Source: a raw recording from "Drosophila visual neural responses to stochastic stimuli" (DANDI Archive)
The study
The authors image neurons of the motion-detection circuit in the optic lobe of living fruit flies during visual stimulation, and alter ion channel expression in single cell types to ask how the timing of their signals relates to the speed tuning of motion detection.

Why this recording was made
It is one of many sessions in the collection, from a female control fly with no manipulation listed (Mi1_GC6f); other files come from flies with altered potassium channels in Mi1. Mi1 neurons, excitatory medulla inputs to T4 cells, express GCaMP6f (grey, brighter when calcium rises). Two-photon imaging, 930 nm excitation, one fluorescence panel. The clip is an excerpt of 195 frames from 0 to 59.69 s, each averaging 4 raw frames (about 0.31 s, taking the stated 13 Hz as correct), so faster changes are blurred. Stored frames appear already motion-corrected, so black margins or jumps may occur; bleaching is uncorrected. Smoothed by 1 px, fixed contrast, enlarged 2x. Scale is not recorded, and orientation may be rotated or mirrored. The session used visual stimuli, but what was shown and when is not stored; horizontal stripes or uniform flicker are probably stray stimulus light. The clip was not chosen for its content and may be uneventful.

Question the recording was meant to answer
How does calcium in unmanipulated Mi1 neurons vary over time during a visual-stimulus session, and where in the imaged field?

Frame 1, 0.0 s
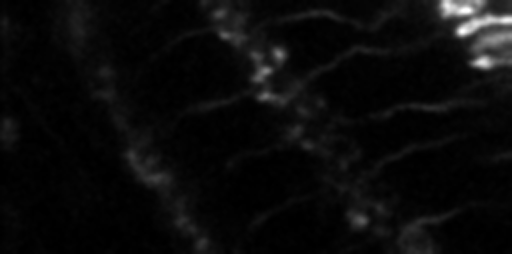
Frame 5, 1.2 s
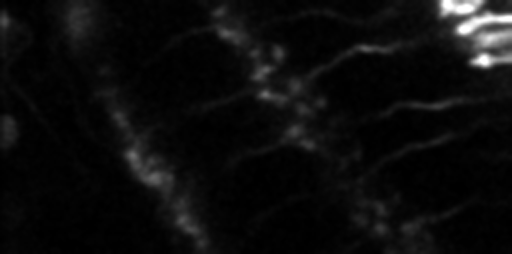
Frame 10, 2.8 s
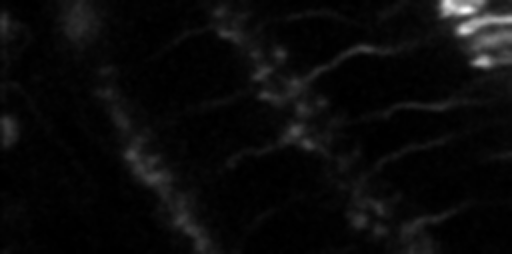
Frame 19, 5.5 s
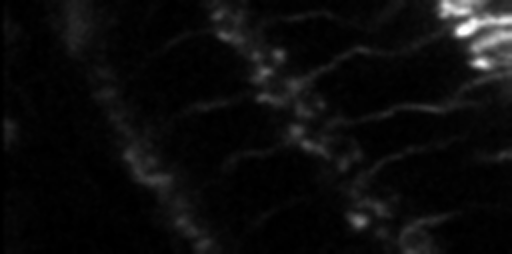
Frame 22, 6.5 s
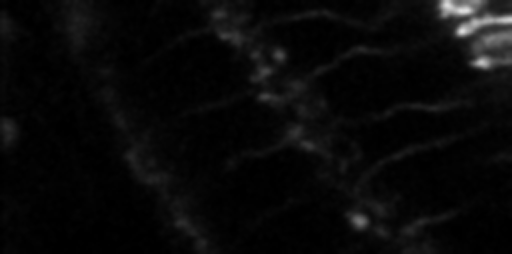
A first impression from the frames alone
Regular 10 s alternation with opposite sign in different Mi1 structures. Seen: the far-end varicosity steps up near 5, 15, 25, 35, 45 and 55 s and falls near 10, 20, 30, 40 and 50 s. Its weakening from 0 to 1.2 s fits one more fall at the start. The central neurite, paired varicosities and rounded profile tend to do the opposite. Established: Mi1 is an ON cell, so a uniform light step should drive all columns with the same sign. Inference: either the stimulus is spatially structured, some columns are suppressed through their surround, or not every labelled structure is Mi1. The background does not predict opposite signs within one field.

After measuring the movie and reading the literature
One bright spot runs opposite to its neighbours
In one recording of a fly's visual system, a single labelled swelling switches between bright and dim every five seconds through six cycles, probably in step with an unrecorded visual stimulus, while other labelled structures follow the same beat more weakly, some in the opposite direction.

Not testable here, and needed for any cause: a stimulus log, receptive fields, a dark control, a z-stack and a calcium-insensitive channel.

The observation holds. In this one movie, one varicosity at the far end of the middle layer steps up near 5, 15, 25, 35, 45 and 55 s and down near 0, 10, 20, 30, 40 and 50 s. It is brighter in the second half of 6/6 cycles, almost double on average. Of 14 other boxes, two go consistently the opposite way (centre cluster, rounded profile), two go the same way (near varicosity, outer-layer top), two are opposite in 5/6 cycles, and eight are unreliable. Square waves at eight other periods fit almost nothing. The central neurite is opposite in the pixel map, but my box missed most of it.

The pattern is not cleanly two-phase: some structures lag by a quarter cycle.

In-plane motion, spot broadening and saturation do not explain the step. Averaging four raw frames blurs edges but would not create it; aliasing of fast flicker is unlikely, though raw frames were not available. The 10 s value depends on the stated 13 Hz.

A stimulus schedule is the best reading, about 80%. The beat recurs in 4 of 5 other movies. Mixed signs are less general: clear in one, weak in another, absent in three including this fly's other recording. That location on the retina sets the sign is inferred from two groups in one map, untraced.

After removing the slow steps, the varicosity still moves opposite to the average of the other boxes (r -0.38, shuffle p 0.001; 13/14 negative, 9/14 individually at uncorrected p<0.05). Four facts weigh against calling this an inverted cell. The effect is confined to one averaged frame, where focus jitter could mimic it. The adjoining neurite shows none. Structures sharing its slow sign oppose it most on the fast scale. The small spot sharing its slow wave does not show significant fast inversion. I therefore treat fast inversion as a lead only.

The nearest paper opened, PMC13211874, shows Mi1 giving a plateau to 5 s light and returning to baseline in 5 s dark, with one polarity. What remains new is mixed sign within a field and one opposite square-wave site, seen once. It could be Mi1 under surround suppression, a different labelled cell, or ordinary Mi1 viewing a differently timed patch. The source paper could not be opened. The alternation itself is probably the experimental protocol.

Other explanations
For why the far varicosity is opposite:
1. Mi1 suppressed through its surround, or with its receptive field off the pattern: about 35%. For: r 0.90 step of sign opposite to the centre cluster. Against: no surround was measured; the adjoining neurite is not modulated.
2. Labelled cell that is not Mi1 (sustained or OFF-like): about 30%. For: square plateau, no trace shared with the adjoining neurite (r -0.03). Against: no morphology; mixed signs occur in ordinary-looking clusters too.
3. Ordinary Mi1 whose small patch of screen simply had the opposite schedule: about 25%. For: the near varicosity and outer-layer top share its slow sign. Against: its own trace is far squarer and less noisy than theirs.

For the beat itself:
4. Uniform flashes driving all Mi1 with one sign: under 10%; two boxes go up and two down in 6/6 cycles.
5. Focus change: under 5% for the slow steps, but about 25% for the fast inversion, which is confined to one averaged frame and could be z-jitter. In-plane regression leaves it (r -0.39), but z was not measurable; weak correlations with vertical shift exist (0.22).
6. Stray light: under 3%; cannot give both signs.
7. Aliased fast flicker: under 5%; edges are abrupt and a third harmonic is present, but raw 13 Hz frames were not available.
8. Endogenous rhythm: under 3%.

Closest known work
Nearest: PMC13211874 (opened). Mi1 GCaMP6f with full-field ON and OFF flashes of 5 s each; transient then sustained plateau at ON, baseline at OFF. Same: cell type, indicator, 10 s cycle, plateau. Differs: known stimulus, one polarity in the passages read. Left as new: mixed signs in one field and one opposite square-wave site, in one recording.
PMC10256145 (opened): a dynamic surround reduces the Mi1 step response to 67%; reduction, not inversion.
PMC12672718 (opened): pronounced antagonistic surrounds in L3 and Mi4, sustained Mi9; relevant to a non-Mi1 label.
PMC6079023 (opened): Mi1 calcium falls when L1 is activated, so decreases are measurable.
PMC8371135 (opened): contrast opponency in T5 inputs; not Mi1.
PMC5435463 (opened) and PMC7485980 (opened): nothing bearing on sign.

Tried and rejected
Frozen noise repeating every 10 s: within-half residuals barely repeat (-0.07 to 0.28). Noise / blank alternation in the main movie: not shown, variability is similar in both halves. Dark background as stimulus proxy: clipped and quantised, unusable. In-plane motion, spot broadening, saturation: checked, not the cause. Searches on Mi1 surrounds and inverted responses found no inverted Mi1 site; weak evidence, as the collection is partial.
Processing: averaging four raw frames blurs edges to about 0.3 s and cannot create a 10 s step, barring aliasing of fast flicker. The excerpt holds only six cycles of a much longer recording. The period is really about 130 raw frames; '10 s' relies on the 13 Hz rate. Single-plane imaging leaves z motion unmeasured. Contrast and gamma do not flip sign.

